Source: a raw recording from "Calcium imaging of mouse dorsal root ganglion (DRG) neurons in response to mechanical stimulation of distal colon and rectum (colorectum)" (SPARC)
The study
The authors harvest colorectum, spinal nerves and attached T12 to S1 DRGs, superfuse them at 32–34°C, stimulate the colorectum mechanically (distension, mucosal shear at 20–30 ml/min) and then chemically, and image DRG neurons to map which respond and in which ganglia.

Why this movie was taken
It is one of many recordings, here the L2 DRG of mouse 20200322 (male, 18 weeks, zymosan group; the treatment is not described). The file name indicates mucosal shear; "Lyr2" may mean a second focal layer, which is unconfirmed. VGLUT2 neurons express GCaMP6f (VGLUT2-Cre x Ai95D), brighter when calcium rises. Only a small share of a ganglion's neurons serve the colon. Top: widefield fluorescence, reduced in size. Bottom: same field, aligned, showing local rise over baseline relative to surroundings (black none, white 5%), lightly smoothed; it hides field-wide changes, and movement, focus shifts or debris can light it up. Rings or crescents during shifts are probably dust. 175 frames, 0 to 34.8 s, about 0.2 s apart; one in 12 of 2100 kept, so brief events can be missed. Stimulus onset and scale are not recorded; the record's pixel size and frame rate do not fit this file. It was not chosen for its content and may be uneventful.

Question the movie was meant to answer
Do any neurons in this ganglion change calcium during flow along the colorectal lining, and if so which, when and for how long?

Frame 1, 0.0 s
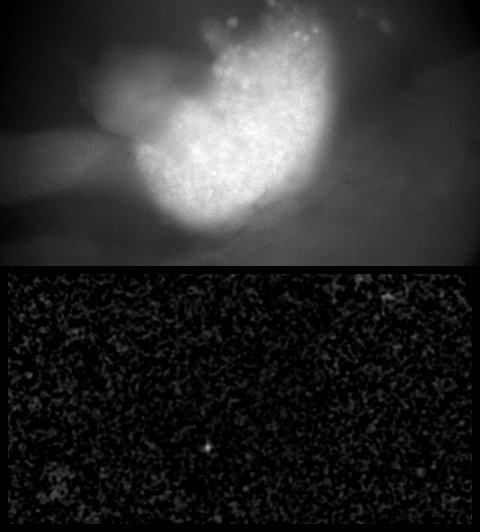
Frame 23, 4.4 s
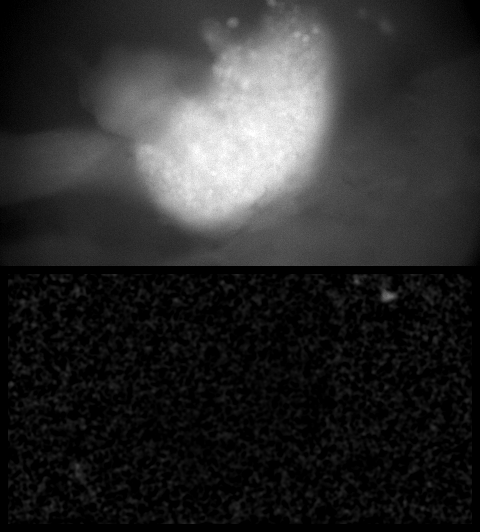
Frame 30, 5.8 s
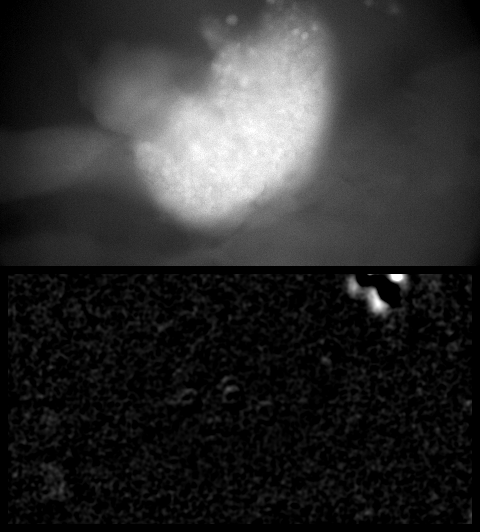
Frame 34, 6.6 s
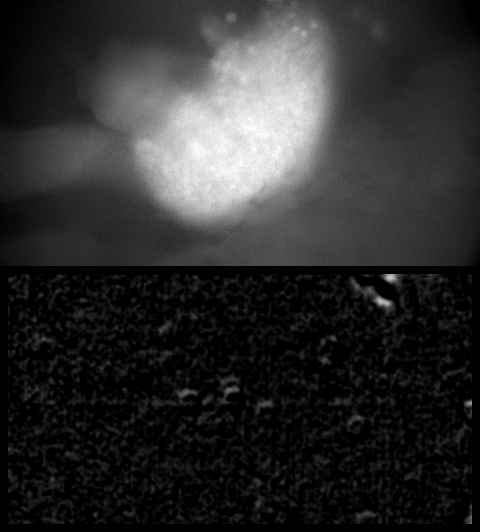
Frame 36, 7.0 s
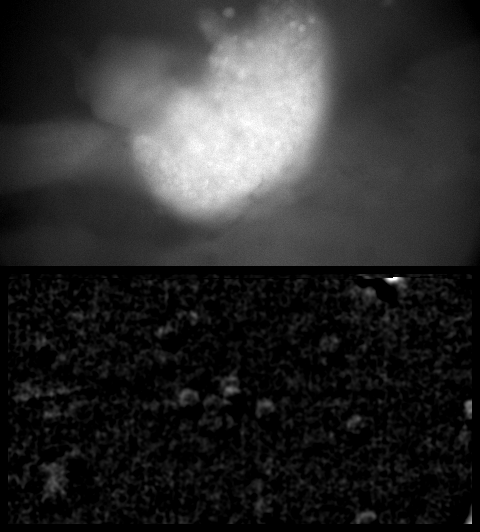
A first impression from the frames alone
One VGLUT2 neuron fires three separated bursts in an otherwise nearly silent ganglion. Seen: one compact, soma-sized rise at the same tissue position at 0 to about 2.4 s, about 8.0 to 9.4 s and about 17.6 to 20.4 s, with silent gaps and the largest rise (about 4 to 5%) in the last burst. The first and last bursts occur with the ganglion nearly still and the middle one during tugging, so no single movement state explains all three. The soma is also silent in the same tissue positions before (7.4 s) and after (10.0 s) the middle burst. Known: DRG somata are normally mostly silent, and inflammation can make some of them fire spontaneously. Inference: ongoing bursting in a zymosan-group mouse, or sparse colonic input. The treatment is not described, so sensitization is only a candidate.

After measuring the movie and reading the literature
One sensory neuron bursts before and during flow
In an isolated mouse sensory ganglion one nerve cell lit up three times for two to three seconds, once before and twice during the likely period of flow through the attached gut, and probably again once in each of three other recordings, with no fixed delay after a stimulus.

The observation holds for one cell: 3 of 3 claimed bursts are in the raw fluorescence after my own registration, from file start to about 2 s, 7.4 to 9.8 s and 17.4 to 20.4 s. In a blind scan the spot beats all 779 control positions and its three largest events are exactly these bursts. The middle burst occurs during tugging, but it moves with the tissue and not with the sensor, and is absent at equal displacement outside the burst. The rise panel's smoothing did not make them, and keeping one frame in 12 cannot create events lasting 9 to 15 frames, though it hides spikes and rise time.

What they mean is less certain. No valve log, no-stimulus recording or nerve block is available. Tissue displacement suggests flow from about 5 to 27 s. One of three bursts precedes it, so this flow cannot explain all three, but an after-effect of an earlier stimulus cannot be excluded. Across four recordings of this ganglion I accept six bursts. Of the five with a visible onset, four start inside inferred stimulus periods where three are expected by chance (P 0.35): the timing does not decide. Latencies are scattered from 2 to 17 s, and the cell gives no fresh response to the largest distension step. I put ongoing, stimulus-independent bursting at about 70%.

The cell is probably the same one in the other movies. The Lyr1 shear event beats every control in the blind scan, dim and blurred as expected out of focus. The two distension events sit at the same position when local epochs are compared, but 10 and 25 of 779 controls score higher in the blind scan because dust lights up as the tissue shifts, so these two are weaker.

Zymosan sensitisation and colonic input are untested. One zymosan mouse was examined, its treatment is undescribed, and of two saline movies one has another cell with two similar bursts, during flow. Axons cut at harvest could also discharge. A possible second active cell lies at the ganglion margin.

The related paper counts neurons that respond to stimulation; a word search found no mention of spontaneous or ongoing firing or zymosan. The nearest paper I opened already shows spontaneous calcium transients in single DRG neurons of inflamed and control mice in vivo (PMC11017743). What is left is one likely example in the ex vivo gut preparation, useful as a caution that a single trial could score such a cell as shear-responsive.

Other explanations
1. Motion, focus or dust: about 2% for the main movie. Against: tissue-frame test, displacement-matched test, two bursts in still frames. It stays a serious rival for the two distension-movie events taken alone.
2. Irregular shear- or distension-sensitive afferent, including delayed or after-discharge responses: about 15%. For: 4 of 5 visible onsets inside inferred stimulus periods; both distension events come late, after the stronger steps. Against: burst 1 before flow; scattered latency; no response to the fourth step. Burst 1 could be an after-effect of an earlier stimulus outside the file.
3. Afferent driven by spontaneous gut contractions: about 10%. Against: almost no ganglion displacement at bursts 1 and 3, which does not exclude small contractions.
4. Others: about 3%, for example overlapping cells.
On cause, within the ongoing reading: zymosan sensitisation is untested (n = 1 zymosan mouse examined, treatment undescribed, 2 saline movies). A saline T13 cell at (147,256) has peaks near 4% at 23.0 and 24.8 s, possibly flow-evoked, so it neither proves nor excludes ongoing activity in saline. Discharge from axons cut at harvest is equally possible (inference).

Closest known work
Nearest opened: PMC11017743 (passages). In vivo GCaMP6s, mouse L4 DRG; spontaneous transients identified by lidocaine block; algorithm finds 23.9% of neurons active in arthritic and 7.9% in saline-injected mice, not significantly different. Same: spontaneous calcium transients in single DRG somata, with and without inflammation. Differs: in vivo, joint or paw, block used. Left as new: one likely example in the ex vivo colorectum-DRG preparation, re-found across two focal layers.
PMC12140901 (passages): clustered spontaneous firing after nerve injury, groups of adjacent cells, not seen in uninjured DRG. Differs: here a single cell.
PMC6513768 (passages): same method, evoked responses; single spikes give over 3% and return to baseline in 1-2 s; no match for 'pontaneous', 'background activity' or 'basal'.
PMC6529466 (not opened, abstract): rapid spontaneous activity in DRG next to an acutely cut nerve.

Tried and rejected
Against my reading, all reported: (a) blind scan fails in both distension movies, 10 and 25 of 779 controls higher; (b) first Lyr1 distension test failed, 70 of 793 higher, and passed only with a nearby baseline chosen after seeing the trace, 1.19% against control maximum 0.54; (c) possible Lyr1 shear rise at 2-4 s not accepted, 0.63% with a control at 0.67, 0.69% in the blind scan; (d) timing test P 0.35, not decisive; (e) after the Lyr2 distension burst the spot stays about 0.7% up until 32 s, during displacement, likely motion; (f) fit of burst 1 decay unreliable; (g) first trace at (175,207) missed the cell through a wrong panel offset; (h) the still-frame detector had only 52 still frames in Lyr2 distension and could not test that burst.
Processing: the bursts are in the raw top panel, so the rise panel's smoothing did not create them. They last 9-15 kept frames, so keeping one in 12 cannot create them, but it can hide spikes and short events. Size reduction and 8-bit depth could merge neighbouring cells. Averaging over chosen epochs could inflate the events in the other movies, hence the blind scan.

